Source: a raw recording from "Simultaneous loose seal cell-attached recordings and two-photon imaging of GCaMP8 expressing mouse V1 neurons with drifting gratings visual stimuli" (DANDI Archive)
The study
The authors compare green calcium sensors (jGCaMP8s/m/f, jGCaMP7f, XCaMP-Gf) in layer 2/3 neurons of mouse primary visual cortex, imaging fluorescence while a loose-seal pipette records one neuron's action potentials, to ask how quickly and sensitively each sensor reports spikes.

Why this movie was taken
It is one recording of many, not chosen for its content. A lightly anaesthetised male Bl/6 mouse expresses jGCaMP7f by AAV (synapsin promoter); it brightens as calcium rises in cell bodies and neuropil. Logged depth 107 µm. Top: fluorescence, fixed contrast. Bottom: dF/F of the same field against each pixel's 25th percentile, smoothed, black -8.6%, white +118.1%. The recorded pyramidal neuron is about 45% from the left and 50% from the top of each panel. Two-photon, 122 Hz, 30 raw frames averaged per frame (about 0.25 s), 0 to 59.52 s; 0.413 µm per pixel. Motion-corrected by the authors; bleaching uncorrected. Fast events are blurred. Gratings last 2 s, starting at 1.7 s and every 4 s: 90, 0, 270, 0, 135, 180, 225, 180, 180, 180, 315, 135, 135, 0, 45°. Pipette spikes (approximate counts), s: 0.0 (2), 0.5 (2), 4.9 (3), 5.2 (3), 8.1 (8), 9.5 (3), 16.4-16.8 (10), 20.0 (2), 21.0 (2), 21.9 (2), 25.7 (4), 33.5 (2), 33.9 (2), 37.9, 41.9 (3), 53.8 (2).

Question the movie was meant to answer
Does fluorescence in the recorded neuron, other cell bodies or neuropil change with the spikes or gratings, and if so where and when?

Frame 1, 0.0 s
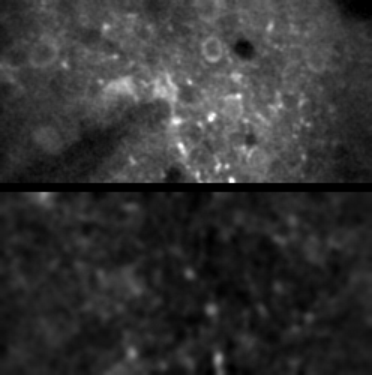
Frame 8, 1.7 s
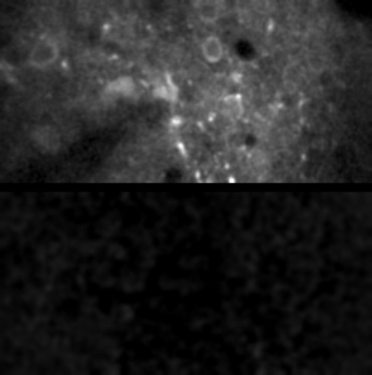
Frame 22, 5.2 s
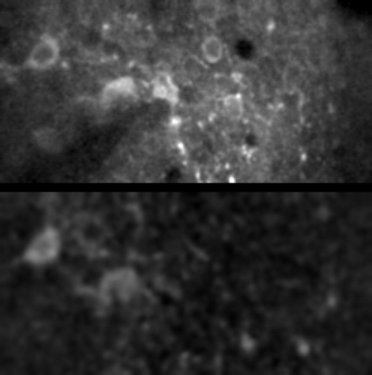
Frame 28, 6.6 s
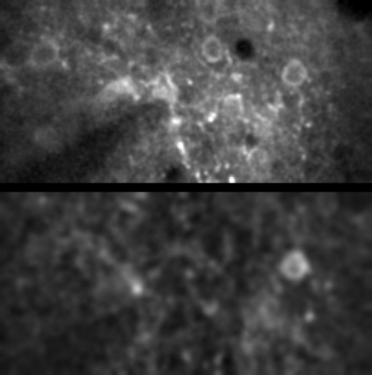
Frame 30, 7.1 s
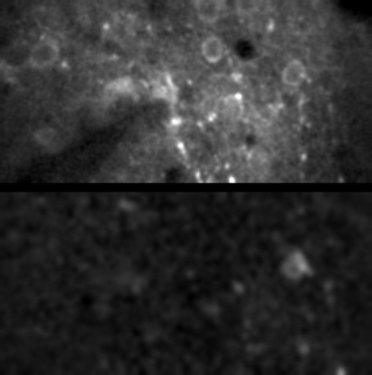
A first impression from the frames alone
The recorded neuron is silent from about 0.25 s after every grating onset until about 0.3 s after offset, and spikes almost only in blanks. Referred to the nearest grating onset, all 16 listed spike events (about 51 spikes) fall either 2.3-4 s into the 4 s cycle or within about 0.2 s of an onset. None falls in the remaining half of the cycle, across all eight directions. The frames agree: every clear somatic rise (5.4, 8.4, 9.6, 16.5, 25.8 s) falls in a blank or within about 0.2 s of a grating onset. The notes call this 'no consistent grating response', but the timing looks like suppression by gratings with release in blanks. Suppressed-by-contrast cells are known in the early visual system. Surround suppression, or gratings interrupting anaesthetic up states, could give the same pattern. The window was chosen after seeing the data and spike times are approximate.

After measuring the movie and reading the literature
Recorded neuron stays quiet during most of each grating
In one minute of recording, none of 51 listed spikes from one visual-cortex neuron in a lightly anaesthetised mouse fell in the main part of a moving striped pattern; they came just after a pattern appeared or in the grey pauses, but with so few bursts it is not shown that the pattern silenced the cell.

What is missing comes first. Whether gratings silence this neuron needs the full spike trace, repeats of the same cell and its membrane potential, and none was available. Of the tests that could be run, the split by time came out weak: neither half of the clip is significant alone (p 0.087 and 0.29), and after 21.5 s the cell fires too little in blanks for its silence in gratings to mean anything.

What is seen is simple. In one cell, over one minute, 0 of 16 listed events (0 of 51 spikes) fall between 0.25 and 2.25 s after a grating onset; 14 spikes fall in the first quarter second and 37 in the rest of the blank. Over the whole clip, shuffled intervals rarely empty any half-cycle (0.2%), but the pattern was noticed first and tested later. Jitter of 0.15 s in the spike times would move two or three events into the gap.

Averaging and excerpting matter. The spikes come from the pipette, so averaging 30 imaging frames did not create the gap, though times are rounded and thresholded. The excerpt is 60 of 160 s, so a gap this clean could vanish in the rest. In the averaged movie every clear soma rise matches a listed burst and none starts in the gap, but doublets mostly sit near noise, four of six onset events are not clear, and one equally small step lies inside a grating at 47.0 s.

The reader's interpretation must be narrowed. Six of 16 events come just after onset, so the cell does not fire almost only in blanks; one is too early to be evoked. Before 21 s it bursts in blanks; afterwards six of seven events are at onsets. I expected the onset spikes to accompany a stronger field response, but the neuropil step is the same at onsets with and without spikes (p 0.39).

The network itself is not silenced: neuropil is higher in gratings and a neighbour has 12 of 13 rises in them. Among the other recordings, 1 of 5 shows a similar gap, the same mouse's other neuron does the opposite, and three are too sparse.

The best account is a sparse cell not driven by the sustained grating, with some onset spikes and blank-time bursts. Chance grouping and true suppression remain open, and no mechanism was tested. Cells suppressed by contrast are already described in mouse V1 (review); keyword searches of the source paper found nothing on this. What is left as new is one cell's timing.

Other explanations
1. Chance grouping of a few bursts, with the window chosen afterwards, about 28%. For: about 11 bouts; neither half significant alone (p 0.087, 0.29); behaviour changes at about 21 s; only 1 of 5 other movies similar. Against: whole-clip p about 0.002 with the half-cycle free to sit anywhere.

2. Genuine suppression of ongoing firing by full-field gratings (surround suppression or suppressed-by-contrast-like), about 22%. For: in 0-21.5 s, 9 of 9 events in blanks where 8.8 would be expected in an equally long gap. Against: those 9 make only 6 bouts in five gratings; onset spikes; spike-free soma level not lower; untestable after 21.5 s. Not shown for 'all eight directions': five of the eight (90, 270, 225, 315, 45 deg) were shown once each, the last cut short, and 180 deg four times.

3. Gratings interrupt anaesthetic up states network-wide, about 4%. Against: neuropil rises in gratings (2.9 to about 8%) and is lowest in late blanks; neighbour cellR has 12 of 13 rises in gratings; the same mouse's other neuron fires in gratings.

4. Artefact (spike threshold, clock offset, injected current), about 1%. A small subset of cells was microstimulated; whether this one was is unknown. Soma rises match the larger listed bursts.

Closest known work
Nearest opened: PMC6119723 (by keyword), a review: suppressed-by-contrast cells decrease firing below baseline for either contrast sign and are reported in mouse thalamus and V1 (citing Niell and Stryker 2008). Same: less firing during a high-contrast pattern. Differs: this cell also has spikes at onset, and a very low baseline. Left as new: only this one cell's timing.

PMC3040721 (Niell and Stryker 2008): tried, not in the open collection; not read.

PMC4338011 (opened by keyword): full-field gratings in eight directions in isoflurane-anaesthetised mouse V1; stimulation breaks correlated spontaneous activity; cites weaker surround suppression under anaesthesia. Same: similar preparation and stimulus. Differs: population correlations, no single-cell blank preference.

PMC12369306 (opened by keyword): anaesthetised mouse V1; flashed bars give robust onset and sometimes offset spiking. Same: transients. Differs: stimulus and optogenetics.

PMC5946730 (opened by keyword): its model assumes pyramidal cells are not suppressed by stimuli, 'as seen in the data' (population level, awake mice); this points against suppression as a common rule. PMC10727357 (opened by keyword): no match. PMC7092962 (opened by keyword): raises surround suppression by full-screen gratings as a reason for weak superficial responses. PMC5519560 (opened by keyword): visually driven neuropil. PMC3661981 (abstract only): most V1 neurons are suppressed by large stimuli.

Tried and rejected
Circular-shift test: uninformative because the window was fitted to the data. My own earlier argument that onset spikes accompany a larger field-wide onset response: failed, neuropil step p 0.39. The larger soma step at spiking onsets (p 0.003) is not used, because non-spiking onsets include decay from preceding bursts. Up-state interruption: neuropil and cellR rise in gratings. Motion and screen light: absent. A general property of recorded cells: contradicted by 15971985. Pure offset response: contradicted by events at 2.7-3.8 s. Calcium cannot exclude single spikes. Two scripts failed and were rerun as a check.

